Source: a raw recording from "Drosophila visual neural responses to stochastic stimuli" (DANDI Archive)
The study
The authors image neurons of the motion-detection circuit in the optic lobe of living fruit flies viewing visual stimuli, and alter ion channel expression in single cell types to ask how the timing of excitatory and inhibitory inputs relates to the speed tuning of motion detection. Mi1 is a medulla cell type that excites T4, the direction-selective cells for light edges.

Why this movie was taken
It is one of many recordings of cell responses, here from a female control fly with no manipulation listed (Mi1_GC6f); others have altered channels in Mi1. Mi1 neurons express GCaMP6f (brighter when calcium rises), imaged by two-photon microscopy at 930 nm. One grey panel. The clip is an excerpt (raw frames 6517-7296 of 11576), four raw frames averaged per movie frame, 195 frames, 0 to 59.69 s, assuming 13 Hz (the series header says 3 Hz, taken to be an error). Averaging blurs fast changes. Frames appear already motion-corrected, so black margins and jumps can occur; 4 strongly shifted raw frames were moved back. Fixed contrast, light smoothing; scale and orientation not recorded. The stimulus during the clip is not stored; stripes or uniform flicker are probably stray stimulus light. It was not chosen for its content and may be uneventful.

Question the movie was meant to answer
Does calcium in Mi1 neurons of a control fly change over time during a visual stimulation session, and if so, where and how fast?

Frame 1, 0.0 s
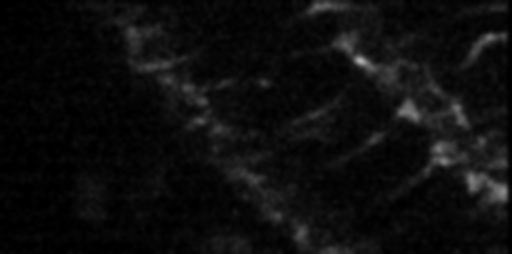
Mi1 neurons repeat once per column across the fly's medulla, each running a slender neurite through the layers and branching mainly in M1, M5 and M9/10. From other work, L1 releases glutamate in the dark and light silences it, so Mi1 depolarizes, calcium enters, and its acetylcholine excites T4 dendrites in M10. The sign flip needs the glutamate-gated chloride channel GluClα somewhere in the circuit, but Mi1 cells that alone lose GluClα still respond to light normally, and GABA acting through Rdl contributes too (PMC6845231). Release from L1 inhibition is therefore only part of how light excites Mi1. T4 compares this drive with differently timed inputs, so the speed of Mi1's response should help set motion tuning. This control fly, with no listed channel change, gives the normal time course against which altered Mi1 cells can be judged.

Here the Mi1 arbors form two roughly parallel bands, joined by fine neurites caught only where they lie in the optical plane. One band is faint and beaded; the other carries larger, brighter swellings, probably presynaptic and dendritic varicosities of neighbouring columns. These are probably two of the three arbor layers, though without known orientation I cannot say which is M10. GCaMP6f is dim in most processes and brighter in a few swellings, as expected near baseline, but a single frame cannot separate high calcium from more indicator or thicker processes. Whether any column is responding must come from changes over time.

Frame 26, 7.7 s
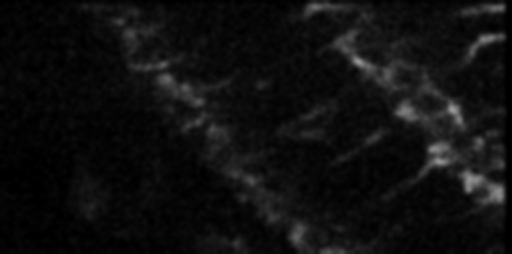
One Mi1 arbor at the edge of the brighter band takes up much calcium and holds it longer than its neighbours, which share only the start of the rise. Between 2.5 and 3.1 s the arbor's inner swelling brightens about threefold. A large triangular varicosity and both bands also peak at 3.1 s, roughly 1.3 to 1.8 times their level at 0.0 s. By 3.7 s the neighbours have fallen most of the way back, while both swellings of the edge arbor remain very bright; they return near their starting level by about 5 s. The tissue sits in nearly the same place during the fall, so this is probably real calcium entry and clearance, slowed by GCaMP6f's own decay. The rise begins as the brain settles after a shift, so refocusing probably adds to it.

The confinement of the late signal fits Mi1's columnar wiring: local light could drive one column's Mi1 for longer. With no stimulus record, spontaneous activity remains possible. An equally bright swelling at 1.2 s may be an earlier transient in the same cell, but a different plane was in view.

Two smaller events follow. The cell bearing a pair of swellings beside the edge arbor brightens about 1.7-fold for roughly 0.3 s at 6.8 s while most arbors change little. At 7.7 s several arbors in both bands rise modestly together.

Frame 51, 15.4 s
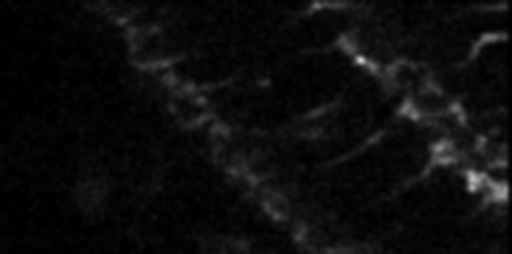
Mi1 arbors in many columns probably share a calcium rise from about 12.0 s, and the edge arbor fires separately before and after it. The shared rise is abrupt: between 11.7 and 12.0 s, within one averaged frame, swellings in the brighter band, their neurites and the fainter band all gain by roughly a third or more while the arbor outlines hold, which favours calcium entry over refocusing. The signal stays high to 13.2 s, drops by 13.5 s, recovers partly to about 14.5 s and is lower again at 15.4 s. A brightening over a wide area could do this; so could spontaneous or state-related drive.

The edge arbor's inner swelling brightens about 1.5-fold at 8.3 to 8.6 s and again at 14.8 to 15.1 s. At 15.1 s it is very bright while its outer partner has already eased and the neighbouring columns are fading, and its outline is unchanged, so focus cannot easily explain it. This repeats the confined activity near 3.7 s and suggests that this column, or this cell, is driven or excitable on its own schedule.

Small axial brain movement still contributes: an oblique neurite appears clearly only near 12.9 s, and one compact swelling in the brighter band tends to sharpen when its neighbours are dim, as at 8.9 and 15.4 s. I treat that swelling as plane-dependent and would not call its changes separate calcium transients.

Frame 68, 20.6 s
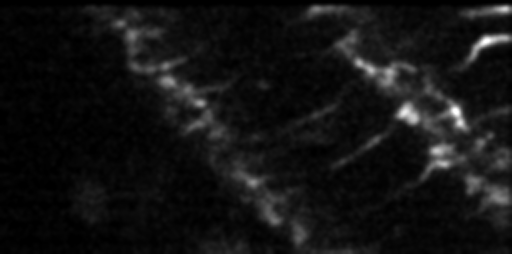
Mi1 arbors in many columns probably take up calcium twice here, briefly at 15.7 to 16.3 s and more strongly by 20.6 s. In the first event the triangular varicosity and the paired swellings gain about 1.6-fold by 16.0 s, the fainter band gains too, and all are back by 16.6 s. The paired swellings rise again alone with the edge arbor at 17.5 to 17.8 s.

From about 18.5 to 20.0 s the brain moved, probably as the fly moved, and different arbors came into view, so their dimness is not a calcium drop and the start of the later rise cannot be timed. Its last step can: between 20.3 and 20.6 s, once the arbors are back in place with nearly the same outlines, GCaMP6f rises by about a third in both bands, most in the varicosities beside the paired swellings and in a neurite at the edge of the brighter band. The edge arbor, in contrast, is dimmer than at 17.8 s.

Elevation in both layers and in the neurites is what a depolarization spreading through whole Mi1 cells would give. Because the rise follows brain movement, drive linked to behavioural state is as good a candidate as light. The focal plane may still differ slightly from 17.8 s, so part of the gain since then could be refocusing.

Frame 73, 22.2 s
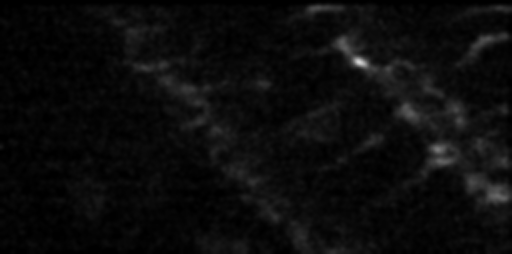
Mi1 neurons in many columns probably lose calcium here in two steps, with a brief rebound between them. GCaMP6f falls by about a third between 20.6 and 20.9 s in both bands and their neurites, recovers partly by 21.5 s, then fades to its lowest at 22.2 s. In the first fall and the rebound the arbors keep nearly the same pattern while their brightness changes, as expected if calcium is cleared and then enters again. The edge arbor fades only slightly, having been dim already at 20.6 s. Loss of light drive, as inhibition of Mi1 returns across columns, would produce this; so would the end of spontaneous or movement-linked drive after the brain's recent shift.

Refocusing adds to the last part. By 22.2 s the visible pattern of branches has itself changed, and the plane-dependent swelling again runs opposite to its neighbours: sharper at 20.9 s, weaker at 21.5 s, and bright at 22.2 s. The very low signal at 22.2 s is therefore partly a less favourable plane, and the full size of the calcium fall cannot be read from it.

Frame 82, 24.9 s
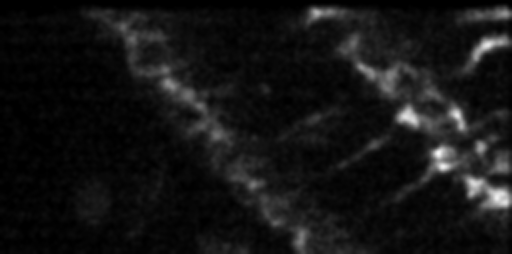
Mi1 neurons in several neighbouring columns take up calcium together here, among the clearest shared rises so far. GCaMP6f stays low to 23.4 s, gains slightly at 23.7 to 24.0 s and dips again at 24.3 s. It then jumps in both bands by 24.6 s, by about 70% overall, and steps up once more by 24.9 s. In that last step the brighter band's swellings gain about another 50%, but the fainter band only about 10 to 20%. The whole rise therefore takes about 0.6 s.

Refocusing may add to it: the plane-dependent swelling weakens from 23.1 to 24.0 s as its neighbours gain, and the brain is displaced slightly at the peak. It explains the last step less well. From 24.6 to 24.9 s the arbors keep nearly the same outlines, yet several brighten at once, including the outermost swellings of the edge arbor, which had stayed dim since 20.6 s. Light driving these columns could do this; spontaneous or state-related activity could too. The weak final gain in the other band may reflect smaller calcium entry in that layer, its thinner processes, or different cells.

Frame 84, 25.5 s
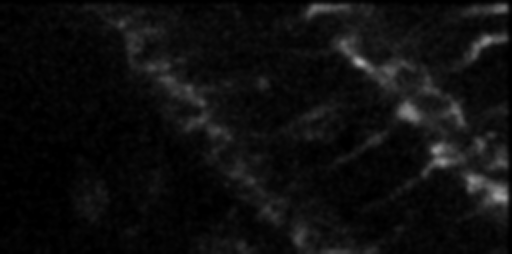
Mi1 neurons in several columns probably lose calcium together here, ending the shared rise within about 0.6 s. GCaMP6f falls by 25.2 s in the paired swellings, their neighbours and the outermost swellings of the brighter band, then further by 25.5 s; the fainter band fades too. The steepest loss is in the large varicosities that had brightened most, while their linking neurites change less. That fits calcium being cleared after a short entry, for instance as L1 resumes releasing glutamate and its chloride channel closes Mi1 down, although loss of spontaneous or state-related drive would look the same. The indicator's own decay means calcium itself probably fell faster.

Refocusing still contributes: outlines shift slightly, and one short stretch of the brighter band gains by 25.5 s, against the trend, as it would if the plane moved. Stray stimulus light at 24.9 s would lift the dark background about as much as the swellings, so it cannot explain their larger loss.

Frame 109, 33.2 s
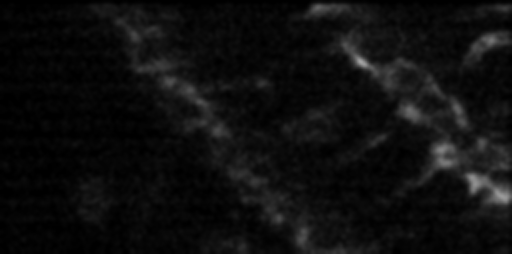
Mi1 neurons in several columns probably take up calcium in a series of short shared rises here, with neighbouring columns peaking at different times. GCaMP6f climbs in both bands from 26.5 to 27.1 s, dips at 27.4 s, and rises again to 28.3 to 28.6 s. The paired swellings are high at 26.8 s, lower by 28.0 s and up again at 28.6 s. The triangular varicosity instead peaks late, at 28.3 to 28.6 s, about twice its level at 25.5 s, with its neurite also bright. Most arbors are low by 29.2 to 29.5 s.

Two smaller rises follow. The triangular varicosity and the fainter band nearly double between 29.5 and 29.8 s and stay up to 30.5 s. At 31.4 to 31.7 s the edge arbor and the paired swellings lead another shared rise, which is over by 32.0 s. From then to 33.2 s most arbors stay near baseline.

Focus alone explains this poorly: at 30.8 s the fine neurites look much as they did at 28.0 s, yet the triangular varicosity and the fainter band are far dimmer. But the plane-dependent swelling sharpens in the troughs and weakens at the peaks, so small axial movement probably exaggerates each swing. Changing light over different columns could produce the stagger; recurring spontaneous drive could too.

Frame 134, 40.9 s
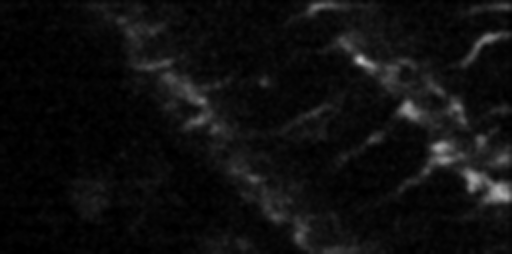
One Mi1 arbor at the edge of the field takes up its largest calcium load so far, overlapping with shorter rises in neighbouring columns. A shared rise comes first: at 34.2 to 34.5 s both bands brighten, by about 1.7-fold in the triangular varicosity, and ease by 34.8 s. The edge arbor, probably the one that fired near 3.7 s, then climbs alone. Between 34.8 and 35.4 s its swellings more than double and saturate the display, hiding the true peak, while the other arbors stay low and outlines are little changed, so focus cannot explain it. It stays near its peak to 36.3 s, dips, shows a second hump at about 37.5 s and is not back near its starting level until about 39.4 s. That course suggests sustained or repeated calcium entry plus indicator decay.

The neighbours are not silent throughout. The paired swellings double for under a second around 36.0 s, with a weaker gain in both bands. Arbors away from the pair rise slightly at 38.5 s. At 40.3 s many columns rise together, the paired swellings most, and by 40.9 s they are back near baseline.

Local light could drive the edge column alone, but another long event confined mostly to this arbor also fits unusual excitability of that cell.

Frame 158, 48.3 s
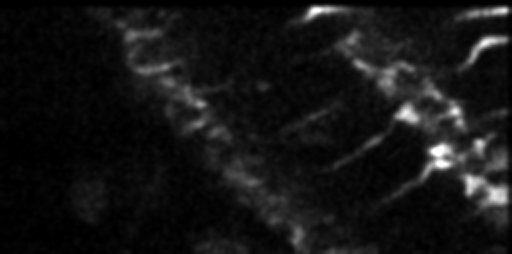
Mi1 neurons take up calcium in three distinct bursts here, recruiting different columns. After small rises at 41.2 and 43.4 s around a low at 42.2 to 42.8 s, GCaMP6f jumps in both bands at 45.8 to 46.2 s, but hardly in the edge arbor. It collapses by 46.5 s, within about 0.3 s. The second burst, from 47.1 to 47.4 s, is led by the paired swellings and the edge arbor, each about doubling since 46.8 s, while the fainter band and the triangular varicosity rise only weakly. By 48.3 s nearly all are up together, the paired swellings and their neurite about as bright as at 47.4 s and the triangular varicosity restored.

The plane-dependent swelling weakens at the peaks, so refocusing probably adds to the rises. It explains the differences between bursts poorly: outlines at 45.8 and 48.3 s are similar, yet the paired and edge swellings are much brighter later. The two swellings of the pair rise and fall almost as one, as parts of one cell should, while cells in other columns follow less closely. A light pattern driving different columns in turn could produce this; so could spontaneous activity. Brightening along the neurite suggests the depolarization extends beyond one varicosity.

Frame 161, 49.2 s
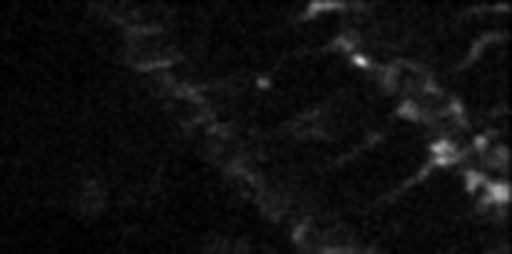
Mi1 neurons in many columns probably lose calcium together here, ending the shared rise within about 0.9 s, but the cell bearing the paired swellings falls later. GCaMP6f is already dropping by 48.6 s in the neighbouring large varicosity, its neurite and the outermost swellings, while the paired swellings stay saturated and look fuller. They remain bright at 48.9 s and fall steeply only by 49.2 s. The outermost swellings reach their lowest at 48.9 s and have begun to recover by 49.2 s; the fainter band dims mainly after 48.6 s. Inhibition returning at slightly different times across columns could produce this order; so could a longer calcium entry in one cell, or the end of spontaneous drive.

Refocusing contributes: the brain is displaced at 48.6 s, the paired swellings merge and then separate again, and the plane-dependent swelling brightens as its neighbours fade. At 49.2 s the outermost swellings keep their 48.3 s outlines closely while being over a third dimmer, so focus alone explains their loss poorly. Elsewhere the pattern matches less well, and the size of the fall is less certain.

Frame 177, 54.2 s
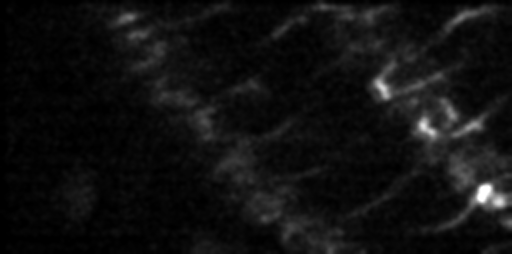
Mi1 neurons in several columns probably take up calcium once more and clear it within about 2.5 s. GCaMP6f rises by 50.2 s in both bands and along the neurites, most strongly in the swellings at the field's edge and the two-lobed varicosity with the long neurite. The edge swellings ease by 50.8 s while one lobe of that varicosity stays near its peak; by 51.7 s both bands are low, and they stay low to 53.2 s. This second rise, soon after the 48.3 s peak, fits light repeatedly silencing L1 and releasing Mi1, though recurring spontaneous drive would look the same.

The plane-dependent swelling dims as the others gain, so refocusing probably adds to the rise. At 52.6 s, however, it and many outlines resemble 50.8 s while the varicosity and fainter band are much dimmer, supporting a real calcium fall.

By 54.2 s the brain has shifted and different Mi1 processes are in view, so their brightness cannot be read as a response.

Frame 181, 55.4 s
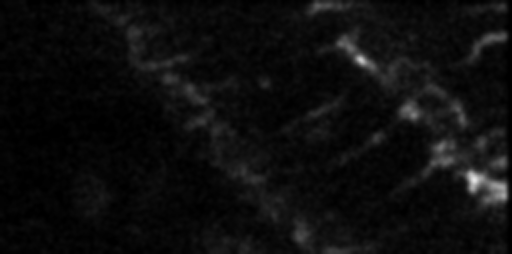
Mi1 neurons in several columns complete a calcium rise at 54.5 s, just after the brain shifted. GCaMP6f climbs further between 54.2 and 54.5 s in the V-shaped varicosity, the ring-shaped arbor beside it and its neurite, by about a third to three quarters, with a weaker gain in the fainter band. The same plane was already brightening between 53.8 and 54.2 s, so the whole rise takes about 0.6 s. By 54.8 s the fainter band and part of the ring have eased, while the V-shaped varicosity stays bright. The main outlines hold, but the neurites reconnect differently, so the plane is still drifting and refocusing probably adds to the gain.

Light could cause this. Because it coincides with brain movement, drive linked to behavioural state is also a candidate: in other work, behavioural activity changes response gain in wide-field motion neurons and some of their upstream circuitry (PMC9651947), and insect flight releases octopamine (PMC3411070). Whether Mi1 was affected that way here is a guess.

By 55.1 s the brain has jumped again and different processes are in view, so the sudden dimness does not show calcium clearance. One edge swelling gains slightly by 55.4 s, too little to call a response while the tissue is still settling.

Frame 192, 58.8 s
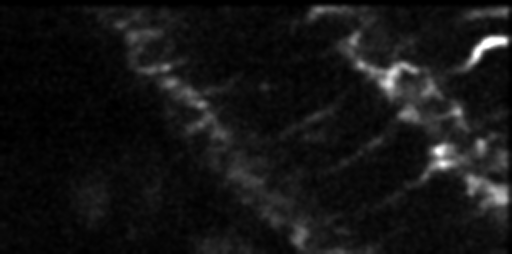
Mi1 neurons in several columns probably take up calcium twice here, at 56.0 s and, more strongly, at 58.8 s. After the brain settles, GCaMP6f rises within about 0.6 s in both bands and their neurites, then falls by 56.6 s. A weak gain at 57.5 s is too small to call. Between 58.2 and 58.8 s the ring-shaped arbor, the paired swellings and a thick process outside the brighter band jump, the process to saturation, while the triangular swelling between ring and pair gains little.

The plane-dependent swelling dims at 56.0 and again at 58.8 s, and the ring's outline sharpens, so refocusing probably adds to both rises. The thick process, however, keeps its shape while brightening greatly, which favours real calcium entry there. The uneven gain suggests some columns were driven harder than others, as a light pattern silencing only some L1 cells could do; spontaneous or movement-linked drive remains possible.

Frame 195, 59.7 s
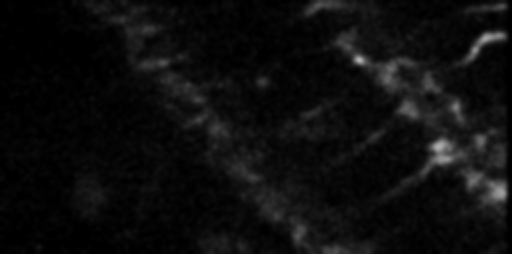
Mi1 neurons in many columns probably lose calcium together here, ending the 58.8 s rise within about 0.9 s, with the cell bearing the paired swellings again falling late. GCaMP6f has already dropped by 59.1 s in the ring-shaped arbor, the thick process and the fainter band. The paired swellings stay near saturation and the outermost swellings gain until 59.1 s, and both fall by 59.4 s. The late fall of the pair resembles that near 49 s, though there the outermost swellings fell early. That cell may receive longer drive or clear calcium more slowly, or inhibition may return later in its column.

The plane-dependent swelling brightens as others fade, so refocusing contributes. It explains the loss poorly in the thick process and paired swellings, which largely keep their outlines.

Over the clip, Mi1 calcium probably did change, repeatedly. Shared rises came every few seconds and mostly lasted under a second, while events in the edge arbor ran from about one to several seconds. Without a stimulus record, light responses cannot be separated from spontaneous or state-linked activity.

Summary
Mi1 neurons carry the light-on signal through each medulla column to T4. From other work, light silences L1 and Mi1 calcium rises; glutamate-gated GluClα and GABA-gated Rdl channels both help, and Mi1 alone can lose GluClα without losing its response (PMC6845231).

Here Mi1 arbors in two bands, probably two medulla layers, rose and fell together again and again. Shared rises came every 1.5 to 5 s in steady stretches, mostly under a second wide and often about double the quiet level. The clearest were at 12.0–13.2, 20.6, 24.9, 28.3, 34.2, 40.3, 45.8, 47.1–48.6, 49.8, 56.0 and 58.8 s; one at 54.5 s came in a shifted plane. One arbor at the field's edge also acted on its own: it outlasted its neighbours at 3.7 s, its inner swelling brightened at 8.6 and 14.8–15.1 s, and it saturated the display from 35.4 s, returning only by about 39.4 s. The quiet level did not drift. The brain shifted near 1.2–2.2, 18.5–20.0 and 53.5–54.8 s, exposing other processes.

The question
Partly answered. Calcium in Mi1 probably does change, mostly as brief transients. The best evidence is the edge arbor at 3–5, 14.8–15.4 and 34.8–39.4 s, then the shared steps at 11.7–12.0, 20.3–20.9 and 24.6–25.2 s, where the pattern of arbors holds while brightness changes. Changes are largest in the edge arbor, at least fourfold; other brighter-band varicosities swing about 2.2-fold and the fainter band about 1.9-fold, so the two layers differ little in proportion. Rises take about 0.3–0.6 s, limited by averaging, GCaMP6f kinetics and an assumed frame rate. Three other control recordings show similar brief rises. Here, unlike there, brightness partly follows small brain displacements, so movement exaggerates some rises, and without a stimulus record the cause remains unknown. This clip cannot show what altered channels would change.

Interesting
1. One edge arbor repeatedly took up calcium out of step with its neighbours, once for several seconds. It could be unusually excitable, or its column could have received local light. The transients are fairly certain; the shared identity is probable and the cause unknown. Image in darkness, then map its receptive field.

2. Columns were recruited differently: both bands without the edge arbor at 45.8 s, the paired swellings and edge arbor at 47.4 s, the ring-shaped arbor and thick process at 58.8 s. This is what a patterned stimulus driving single columns would give. Confidence is moderate. Align the recording to the stimulus and map each cell's receptive field.

3. The cell bearing the paired swellings fell later than most neighbours near 49 and 59 s, but not near 25 s. Columns may differ in input timing or calcium clearance. Confidence is low, given two events and some refocusing. Repeat full-field flashes with volumetric imaging and a calcium-insensitive reference marker.

